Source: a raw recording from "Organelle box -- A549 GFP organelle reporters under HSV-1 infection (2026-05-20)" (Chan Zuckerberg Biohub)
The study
Live A549 human lung adenocarcinoma cells, each well carrying one of eight GFP-tagged organelle markers, are filmed uninfected or infected with mCherry-tagged herpes simplex virus 1 (HSV-1) at MOI 3. The collection pairs organelle, label-free, virus and DNA images of the same fields.

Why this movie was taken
It is one of nine uninfected control fields with this marker (well D4); infected fields are in well C4. Fields of one well may overlap and are not independent replicates. Top left: GFP-tagged EEA1, an early endosome marker (maximum projection, which may not span the cells' whole depth). Top right: phase reconstructed from brightfield, one plane. Bottom left: virus mCherry channel, one plane; no virus was added here. Bottom right: Hoechst (DNA), one plane. Spinning-disk confocal, 0.349 µm per pixel. Eight frames, every 3 h from 0 to 21 h, timed from virus addition to the infected wells; cells can move, divide or detach unseen between frames. Fluorescence is reduced in size, with gamma 0.7 and fixed contrast; the brightest parts can saturate. No correction for bleaching, drift or focus was added.

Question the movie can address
What do the EEA1 signal, the cells and their nuclei look like over 21 h without virus, as a baseline for the infected wells?

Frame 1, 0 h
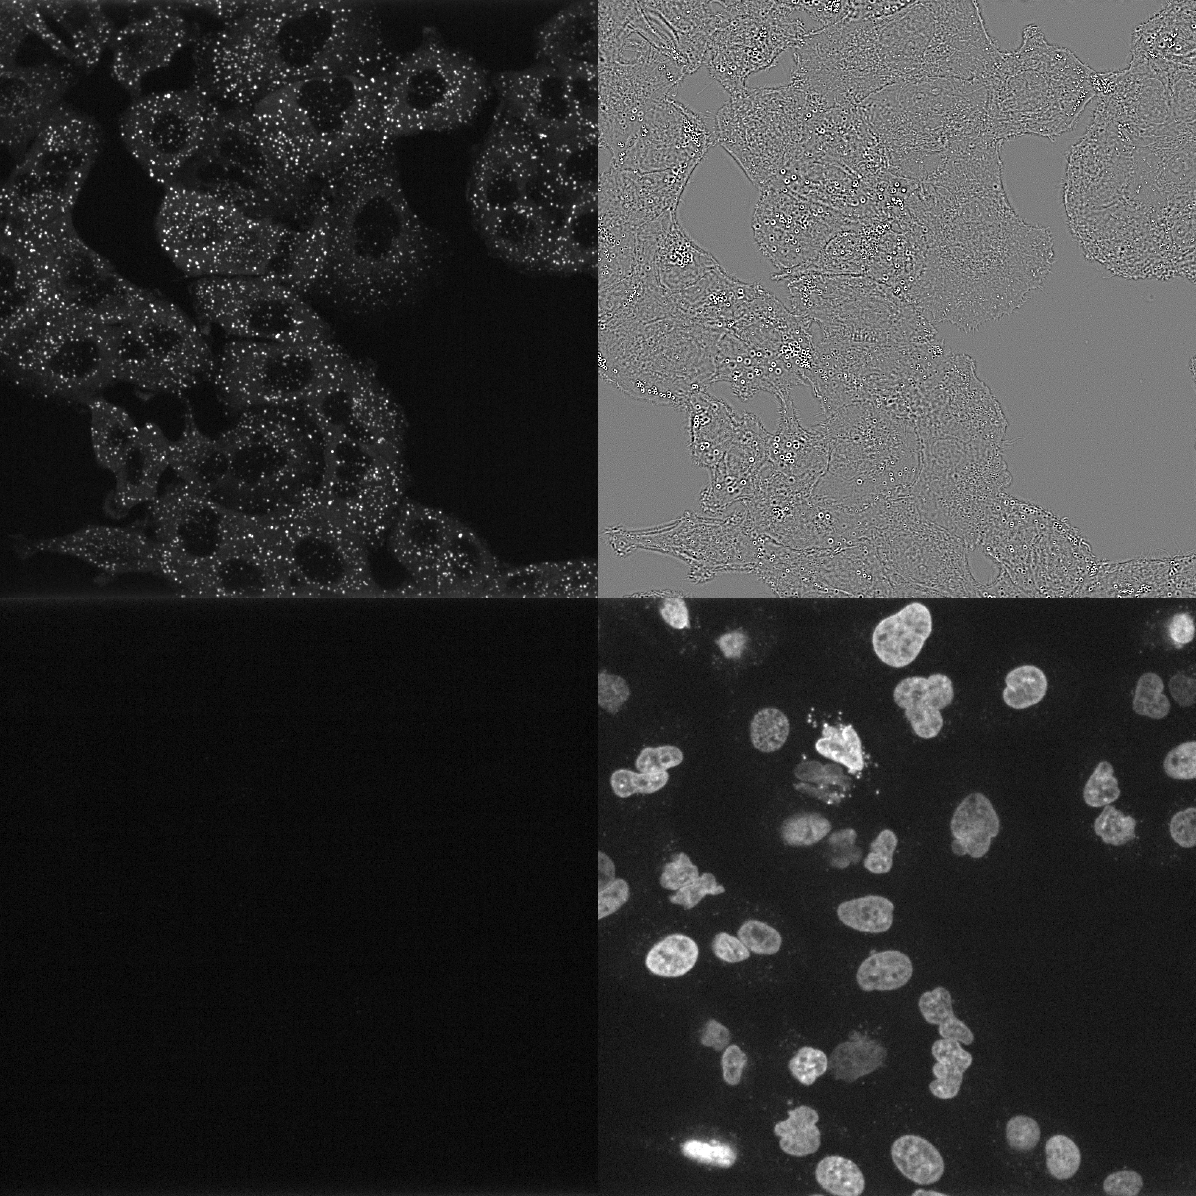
These A549 lung carcinoma cells are sorting what they take up from outside through early endosomes. EEA1 is a tether: in other work, active Rab5 and the lipid PI3P recruit it from the cytosol to early endosomes, where it captures incoming vesicles for fusion before cargo is recycled or sent on to lysosomes. The GFP signal therefore reports where EEA1 sits, not how fast cargo moves. This uninfected well sets the baseline for asking whether HSV-1 alters that compartment, the nuclei or cell survival.

At 0 h nearly every cell carries many discrete EEA1 puncta over a faint cytosolic haze, as expected for membrane-bound and soluble pools. The puncta spread through the cytoplasm; nuclei are dark apart from a few, probably endosomes above or below them in the projection. The cells form a connected, incomplete sheet with broad, flat margins facing bare substrate, so they have room to spread. The mCherry channel is empty, as it should be.

Nuclei vary widely, from smooth ovals to lobed or clustered forms, consistent with an aneuploid tumour line. One compact, very bright nucleus could be mitotic or pyknotic; another bright, irregular one has Hoechst-positive specks nearby, possibly DNA fragments or dye in vesicles, so some cells may already be stressed.

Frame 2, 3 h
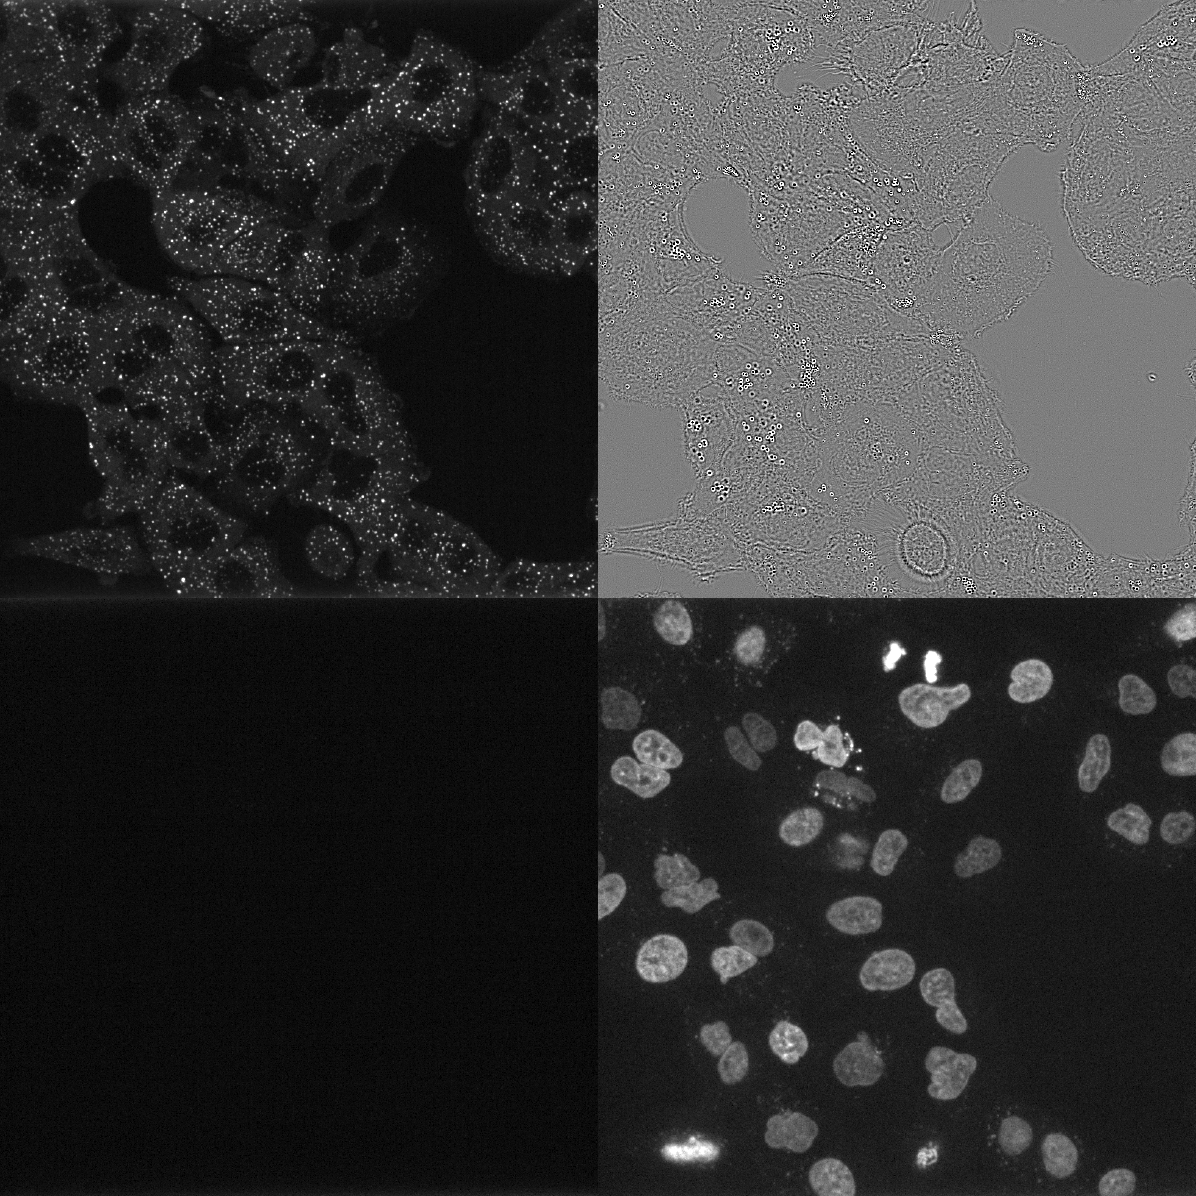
The uninfected cells are proliferating while their early endosomes stay punctate. Near the top of the sheet, two compact, parallel chromatin masses mark a cell in late anaphase or telophase, and retraction fibres beside it suggest recent rounding. The large nucleus previously there is gone, so it is probably the mother's. Two other single nuclei, one with granular, perhaps prophase chromatin at 0 h, have each given way to a pair of smaller nuclei, probably daughters. A flat cell at the lower edge has rounded up on retraction fibres and its chromatin has condensed into a small clump; this fits prometaphase, though early death remains possible. It still holds EEA1 puncta.

Cells have closed some gaps in the sheet by spreading or moving. The very bright compact nucleus persists in a spread, spindle-shaped cell, making ordinary mitosis less likely. The speck-surrounded nucleus also persists, now with smoother lobes, which argues against rapid apoptosis. The virus channel remains empty.

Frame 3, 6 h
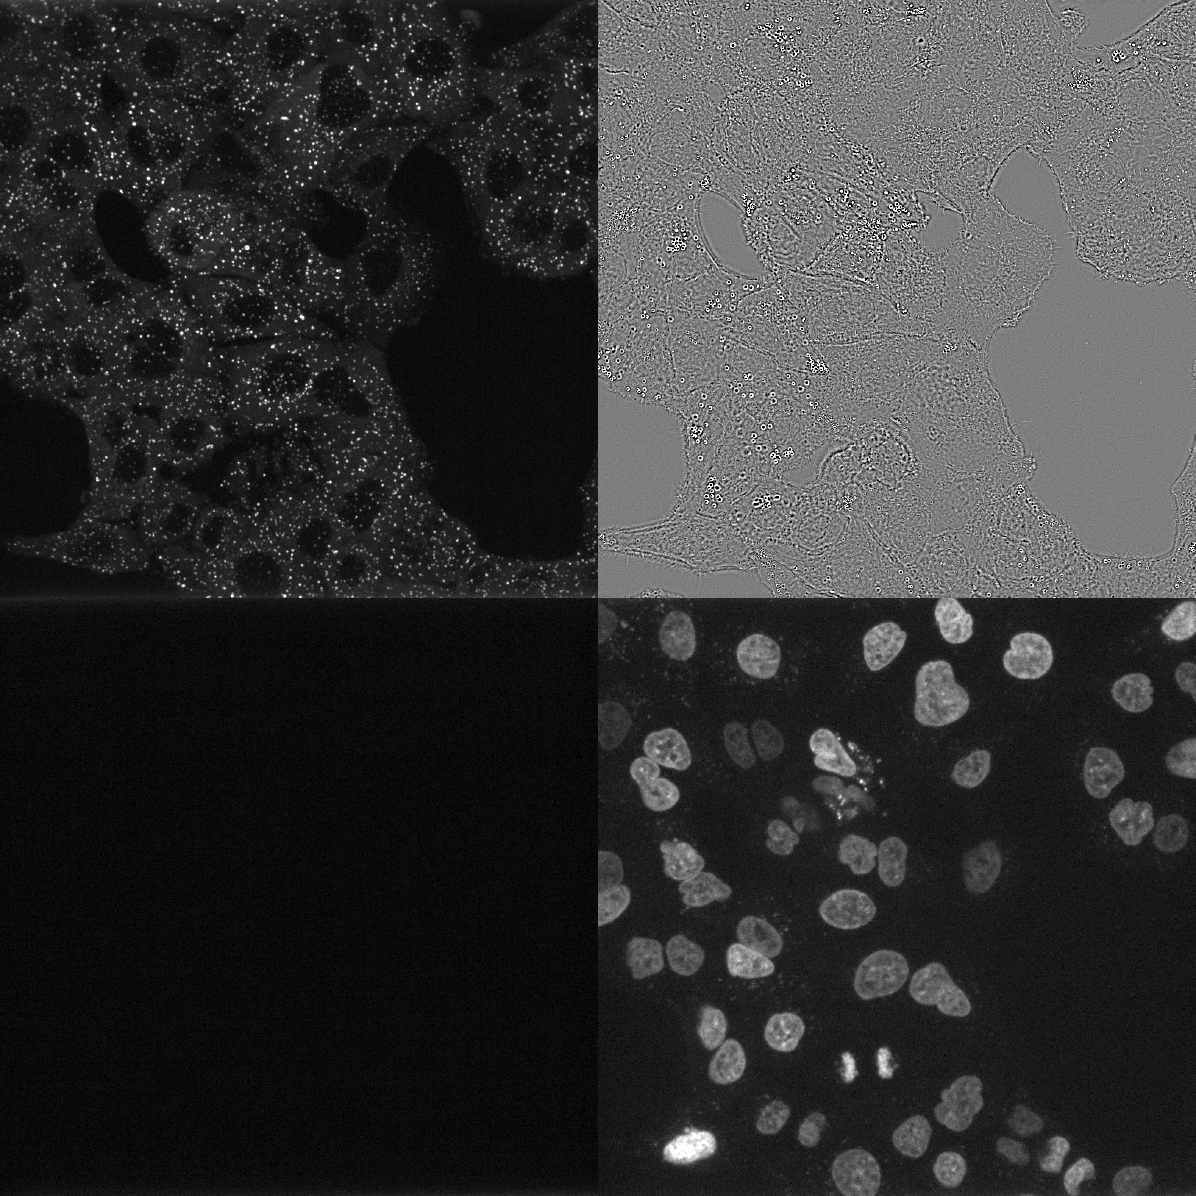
The cells are completing mitosis and returning to interphase without dismantling the punctate early endosome population. The segregating chromatin near the top of the sheet is gone, and two interphase nuclei lie there, probably the re-formed daughters. The rounded cell at the lower edge has flattened, and two neighbouring nuclei occupy its former place. This favours the mitotic reading over early death. At least four other single nuclei, among them the large round nucleus on the left side of the sheet and two at the lower right, have given way to pairs, probably through divisions completed between frames.

Lower in the sheet, another cell is now in anaphase, its chromatin in two parallel masses where one large nucleus lay. Its EEA1 puncta have thinned from about 8 to 2 per 100 µm², although those that remain are about as bright as before. Mitotic changes in endosomes could contribute, but rounding may also carry them out of the projected depth.

The sheet has narrowed some gaps while another has widened, so cells are rearranging as well as spreading. The very bright nucleus persists, and the virus channel stays empty.

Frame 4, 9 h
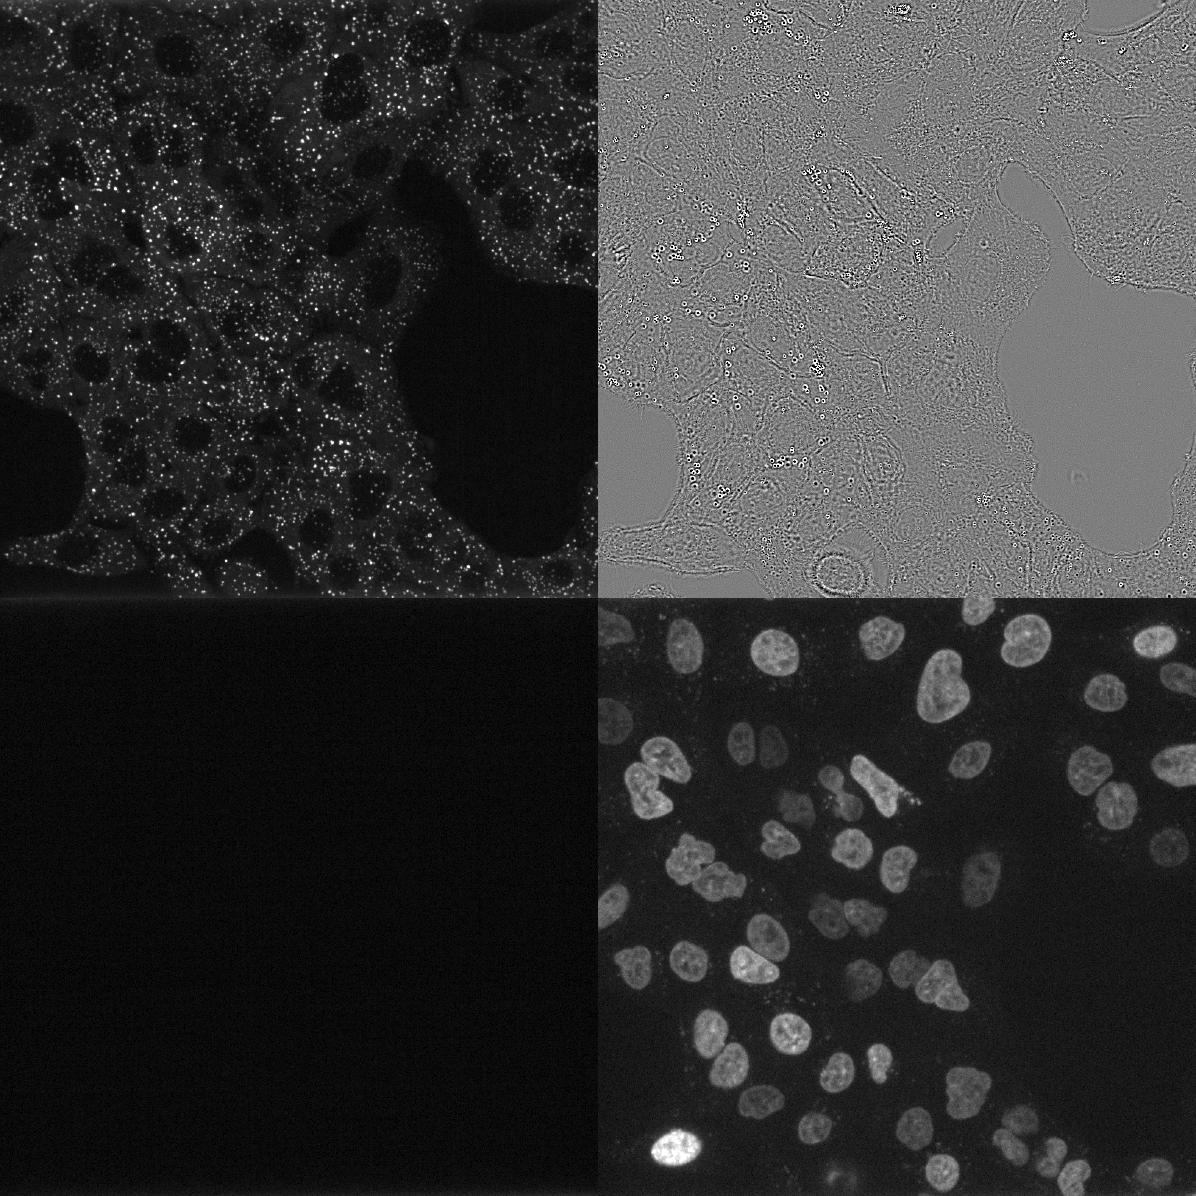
The sheet keeps dividing and closing its gaps while its endosomes stay punctate. The cell in anaphase at 6 h has re-formed two interphase nuclei, and EEA1 puncta again fill that area at about 6 per 100 µm², close to the average for the sheet. The earlier thinning was therefore temporary and local to mitosis, though the frames cannot separate endosome change from rounding out of the projected depth. A cluster of unusually bright puncta has formed about 20 µm away, closer to a lobed, undivided neighbouring nucleus. Two large single nuclei in mid-sheet have each given way to a pair of smaller, dimmer ones, probably daughters of divisions finished unseen.

At the lower edge, a cell with a large interphase nucleus at 6 h has rounded up. Its Hoechst signal is faint and blurred, probably because the chromatin has risen above the single DNA plane; mitotic entry is likely, but death is not excluded.

Neighbours have sealed the oval gap on the left and narrowed another to a slit. The nucleus with nearby Hoechst specks has elongated and fewer specks remain, further against apoptosis. The very bright nucleus persists in a spread cell with EEA1 puncta, so it is not simply a dead remnant. The virus channel is still empty.

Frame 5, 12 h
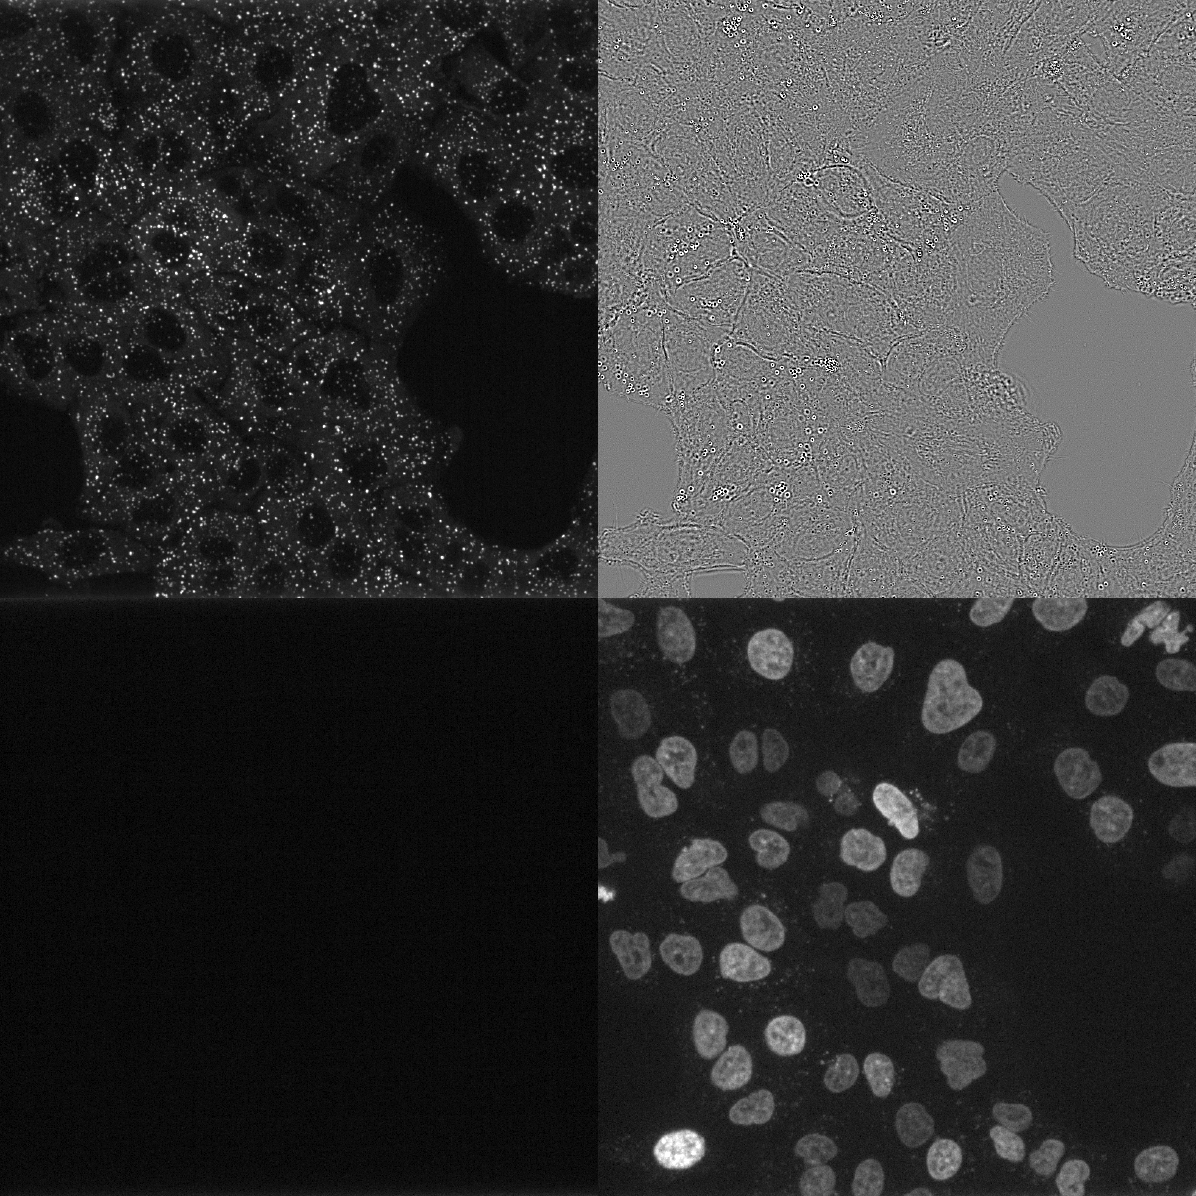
The uninfected cells are still dividing and sealing the sheet, and their early endosomes keep the same punctate form. The rounded cell at the lower edge has flattened, and two small nuclei lie there beside its older neighbour, which favours mitosis over death. Near the upper right corner, one smooth bright nucleus has given way to two bright, irregular masses, probably daughters whose chromatin has not fully relaxed, though abnormal segregation or fragmentation is possible. At the left edge, a small intense chromatin clump where an oval nucleus lay could be a mitotic plate or a pyknotic nucleus.

Spreading neighbours have closed the mid-sheet slit and a lower-edge gap, while the large opening has barely narrowed. The bright EEA1 cluster reported at 9 h has dispersed, so local clustering is transient without virus. The speck-flanked nucleus is brighter and more compact but intact, so stress remains possible. The very bright nucleus persists, and the virus channel stays empty.

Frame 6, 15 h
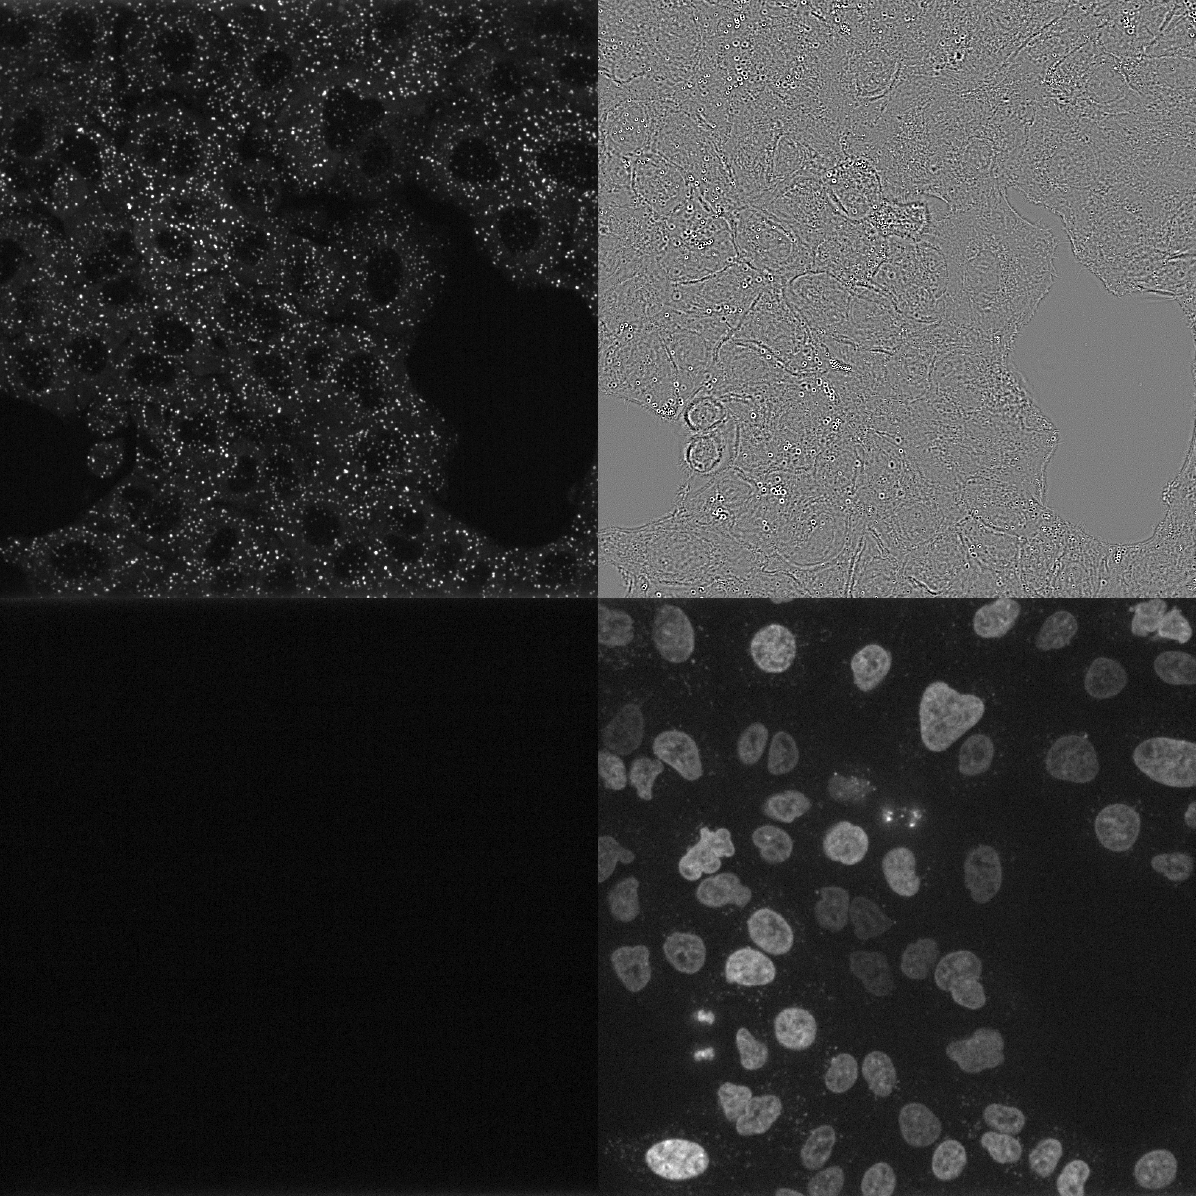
The uninfected sheet keeps dividing, and one of its nuclei is in an ambiguous state. The speck-flanked nucleus has gone, replaced by two small, intense Hoechst-positive clumps about 9 µm apart, with dots between them, inside a contracted, angular, granular cell. Separated chromatin masses in a retracting cell would fit late mitosis lying mostly outside the DNA plane, which captures only about a fifth of that nucleus's earlier Hoechst signal. The dots could be lagging chromatin or some of the old specks. Apoptosis, in which caspases break up the nucleus and the cell contracts, could look similar, so this frame cannot decide. EEA1 is sparse there, but the same cell was almost as poor in puncta at 6 h with its nucleus intact, so the sparseness does not mark death.

At the edge of the left opening, two adjoining rounded cells each hold a compact chromatin clump, as expected of sisters in telophase. They retain EEA1 puncta, so endosomes are present in both, and the bare area beside them has widened slightly as they drew in. The irregular upper-right masses have partly smoothed into paired, still lobed nuclei, supporting relaxing daughter chromatin. An interphase nucleus now lies near the left-edge clump's former place, favouring mitosis. Elsewhere, EEA1 stays punctate, the very bright nucleus persists, and the virus channel is empty.

